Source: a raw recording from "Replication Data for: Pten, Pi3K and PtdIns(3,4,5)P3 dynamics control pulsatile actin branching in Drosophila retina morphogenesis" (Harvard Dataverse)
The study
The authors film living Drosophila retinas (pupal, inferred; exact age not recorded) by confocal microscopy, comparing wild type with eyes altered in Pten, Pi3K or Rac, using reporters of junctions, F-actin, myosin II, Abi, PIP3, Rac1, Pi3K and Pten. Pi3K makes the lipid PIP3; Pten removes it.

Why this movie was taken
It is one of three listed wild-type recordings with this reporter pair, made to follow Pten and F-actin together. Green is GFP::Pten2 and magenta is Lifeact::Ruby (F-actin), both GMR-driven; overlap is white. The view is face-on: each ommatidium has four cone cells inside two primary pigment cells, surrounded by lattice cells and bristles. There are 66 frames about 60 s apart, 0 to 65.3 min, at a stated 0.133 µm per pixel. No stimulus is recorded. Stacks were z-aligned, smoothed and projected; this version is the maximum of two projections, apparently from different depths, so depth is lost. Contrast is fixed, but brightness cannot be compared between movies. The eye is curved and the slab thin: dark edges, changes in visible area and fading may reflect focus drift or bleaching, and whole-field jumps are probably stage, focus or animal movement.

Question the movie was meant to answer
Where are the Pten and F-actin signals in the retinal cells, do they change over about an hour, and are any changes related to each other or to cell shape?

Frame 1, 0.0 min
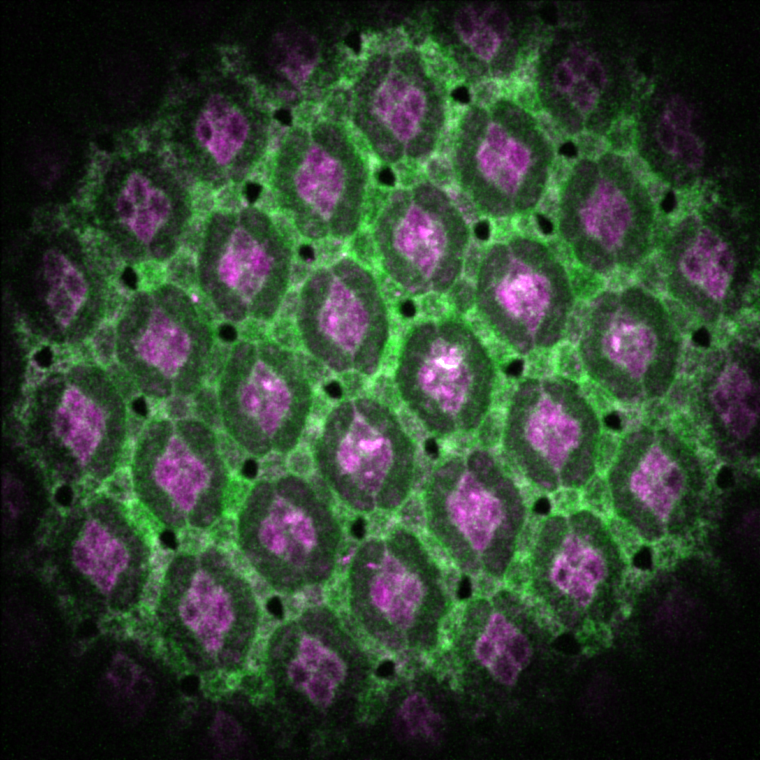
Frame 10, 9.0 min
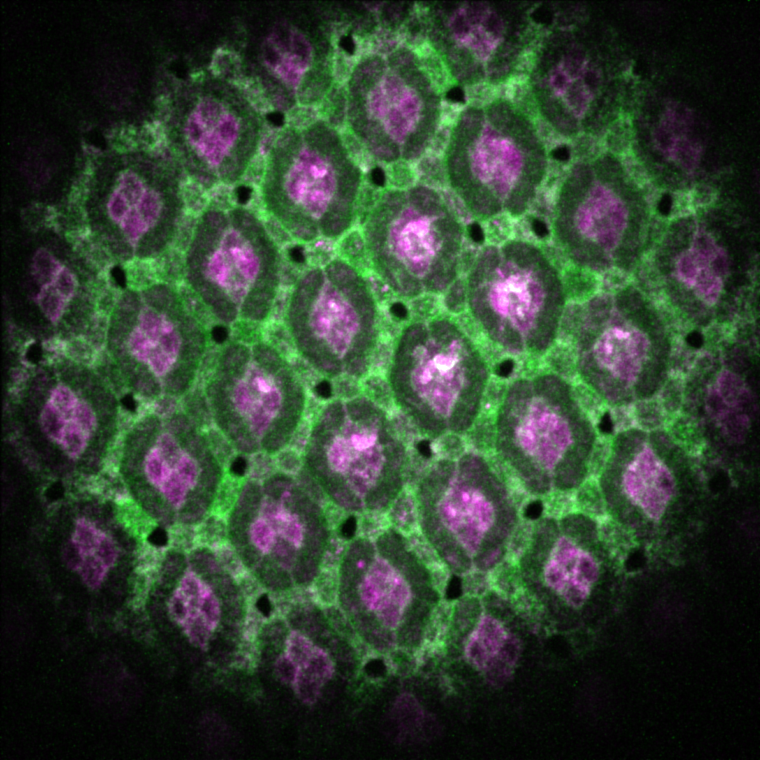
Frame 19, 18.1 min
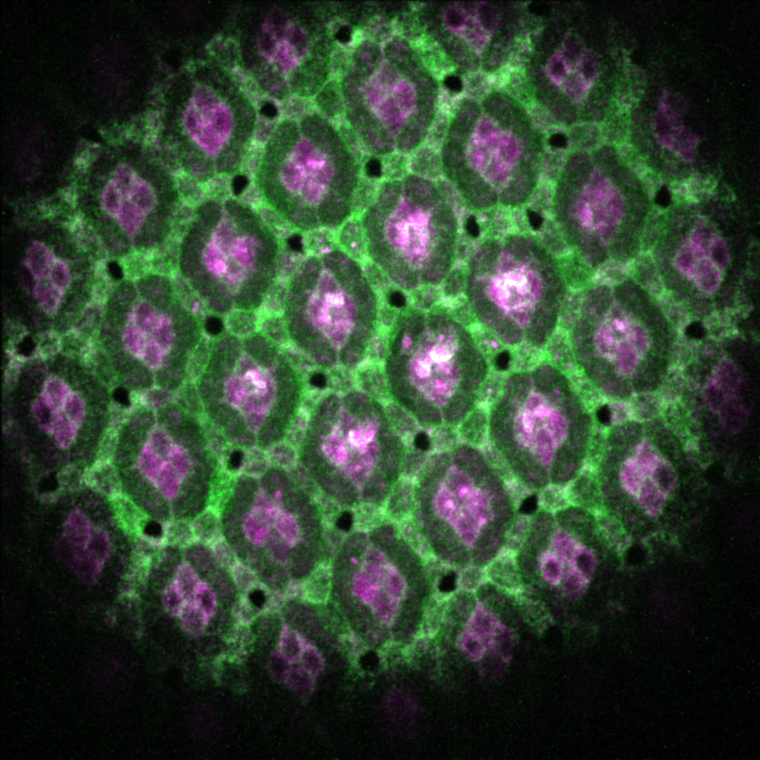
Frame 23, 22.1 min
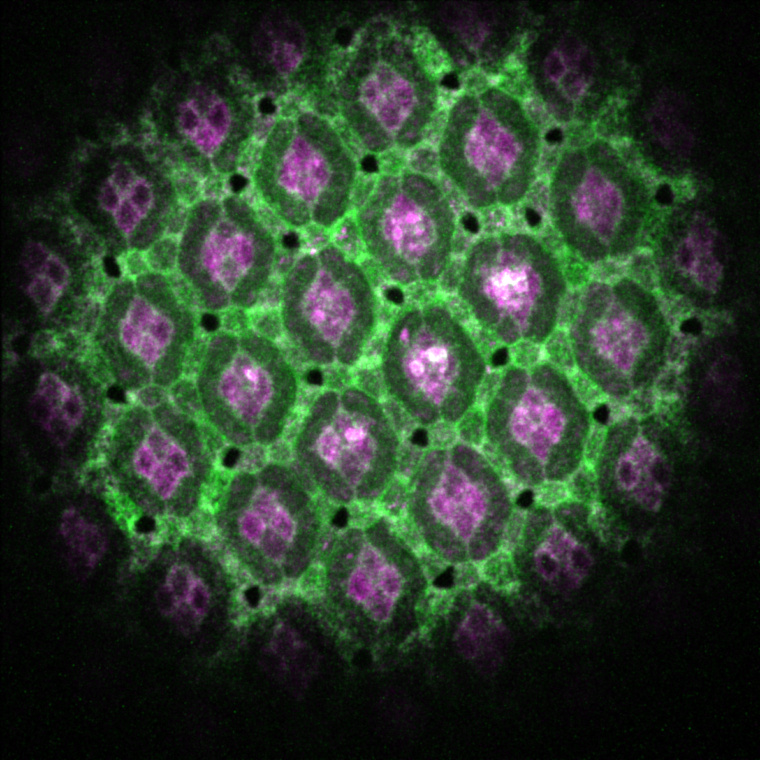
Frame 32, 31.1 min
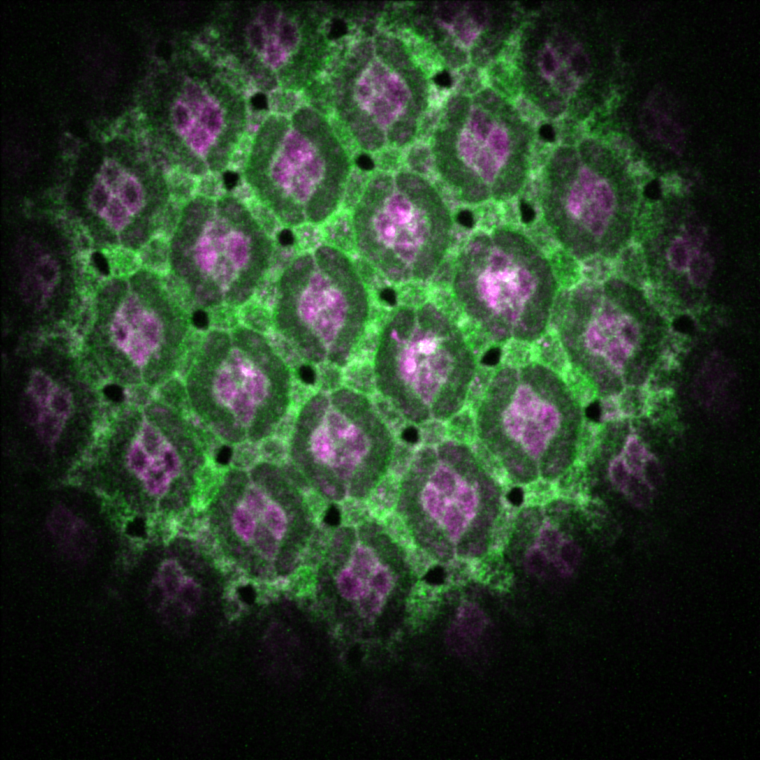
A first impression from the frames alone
Lattice F-actin is modestly higher when contacts are longer and tends to lead, while Pten has at most a weak opposite tendency. From the earlier measurements: about 70–75% of followed contacts show higher Lifeact when longer, against about 44% in time-shifted traces; the median correlation is 0.2–0.3 and Lifeact tends to lead by a minute or two. Pten's median is −0.05 to −0.1. The other two wild-type recordings agree. Established: branched actin can extend contacts and Pten removes PIP3. Inference: actin may help push contacts out, and Pten may act during shortening, but the Pten link is too weak to establish here. Common depth changes could affect length and signal together.

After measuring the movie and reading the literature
Retinal contact actin tends to precede contact lengthening
In three recordings of living wild-type fly retina, actin around contacts between lattice cells tends to be slightly higher one to four minutes before a contact is longest, in about two thirds of 100 contacts, while tagged Pten shows no rhythm that can be trusted.

The decisive tests could not be run: no neutral membrane marker, single planes, myosin reporter or mutant was available, and Pten was not measured on contours drawn without green. What follows concerns lattice-cell contacts in three wild-type recordings only.

The fly retina's lattice cells share short contacts that lengthen and shorten over minutes. The first reader proposed that actin is higher when a contact is long and tends to lead, while Pten is weakly opposite. I tracked 100 contacts using contours drawn from green alone, and 79 using both channels.

A small actin lead is present. In 65% of the 100 contacts Lifeact is positively related to the length reached 2-4 minutes later; the mean correlation is 0.11, against -0.06 in the opposite order, and 3 of 3 movies agree. Swapping contacts or shifting time removes it. Green shows none, which argues against a focus change common to both channels. A planted signal in the main movie returned at the right lag.

Several measurements limit this. Same-minute correlation is zero, and slightly negative at the contact middle. The strip beside the contact leads as strongly. Cell interiors show no lead in one analysis but do in two movies in another. Averages around 225 expansions show a 3% rise that plateaus up to the length peak, without a clear lead, and contractions are not a mirror image. Images stripped of fast actin changes give about -0.15 at zero lag; subtracting this yields +0.17, 77% of 92 contacts positive and a peak two minutes ahead. That resembles the first reader's figures, but only after correction.

Pten's negative value is confined to about one minute around zero. Static images reproduce most of it along the contact, less at its middle. Since green drew the contours, a Pten rhythm is neither shown nor excluded.

Could processing have made this? Merging two depths by maximum could, if a channel-specific depth shift accompanies lengthening; this remains open. Frame averaging for contours was symmetric in time and should not create a lead. Neighbouring contacts share cells, so the intervals are probably too narrow.

Protrusive actin helping contacts expand is a reasonable reading, but the phase of a contractile cycle would give the same order; the cause is untested. The nearest paper I opened, PMC12848579, already describes oscillating contraction and growth of junctional actomyosin at these contacts, and the dataset's title names pulsatile actin branching. Only the lag, its size and the Pten comparison go beyond what I read, and the unread source and sister papers may contain them.

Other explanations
1) Depth, focus or projection. The movie is the pixelwise maximum of two projections. A change common to both channels should give a lead in green and between contacts; green lead is 0.007 [-0.02, 0.04] and swapped contacts 0.008 +/- 0.020. A local, channel-specific depth change coupled to lengthening is not excluded. About 0.15.

2) Geometry and segmentation. It explains the zero-lag dip (static red about -0.15) and part of the Pten value. Against it for the lead: the uncorrected lead-minus-after difference is clear with two segmentations, and frame averaging for contours was symmetric in time. The static control is not perfectly flat at other lags and in movie 2 it enlarges the corrected lead. About 0.1 for the lead, 0.6 for Pten.

3) Phase of a contractile or medioapical actin cycle and not a push. For: flank leads as much as the contact; interiors lead in two movies with one segmentation; correlation turns negative when Lifeact is later; no myosin marker. Against: Lifeact is positively related to lengthening rate and interiors do not lead with green-only contours. About 0.25.

4) Bleaching or slow drift. Against: the lead holds for three high-pass widths. Below 0.03.

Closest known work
PMC12848579: opened, matching passages only. It states that lattice cells have pulsatile medial-apical actomyosin from about 26 h APF and 'oscillations of contraction and growth of ZA-associated actomyosin at LC:LC junctions'. Same: tissue, contacts, pulsing. Left over: sign, size and lag of Lifeact against length, and the Pten comparison, none of which is in the passage read.
PMC11398702: opened, matching passages only. Only cites Del Signore 2018 and Malin 2022.
PMC5856465 (Del Signore 2018): NOT opened, title only. WAVE complex and branched F-actin against contractile force in the same eye; probably the closest, and may already contain the lag.
PMC8908789 (Malin 2022): NOT opened, title only. Contractile and protrusive forces, same system.
PMC10737437 (Rosa-Birriel 2024): NOT opened, title only. Medioapical pulses; bears on rival 3.
PMC10173786: NOT opened, abstract in a check. Lamellipodia-like protrusions at MDCK junctions; different tissue.

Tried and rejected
Unmerged watershed gave false cells inside ommatidia and was replaced. One run printed nothing and was repeated. Total intensity was rejected: it correlates with length at 0.90 by construction. Lifeact/Pten ratio was rejected as same-minute evidence. The first static control kept slow real signal, including a small lead of 0.02-0.06, and was replaced by a stricter one. Static correction of flanks was not relied on: the control itself gives -0.53 for red and -0.60 for green. Bristle contacts (111) show Lifeact lead of 0.01-0.04, but without an interval. Some tracked contours are visibly wrong at field edges. Focus could not be tested directly.

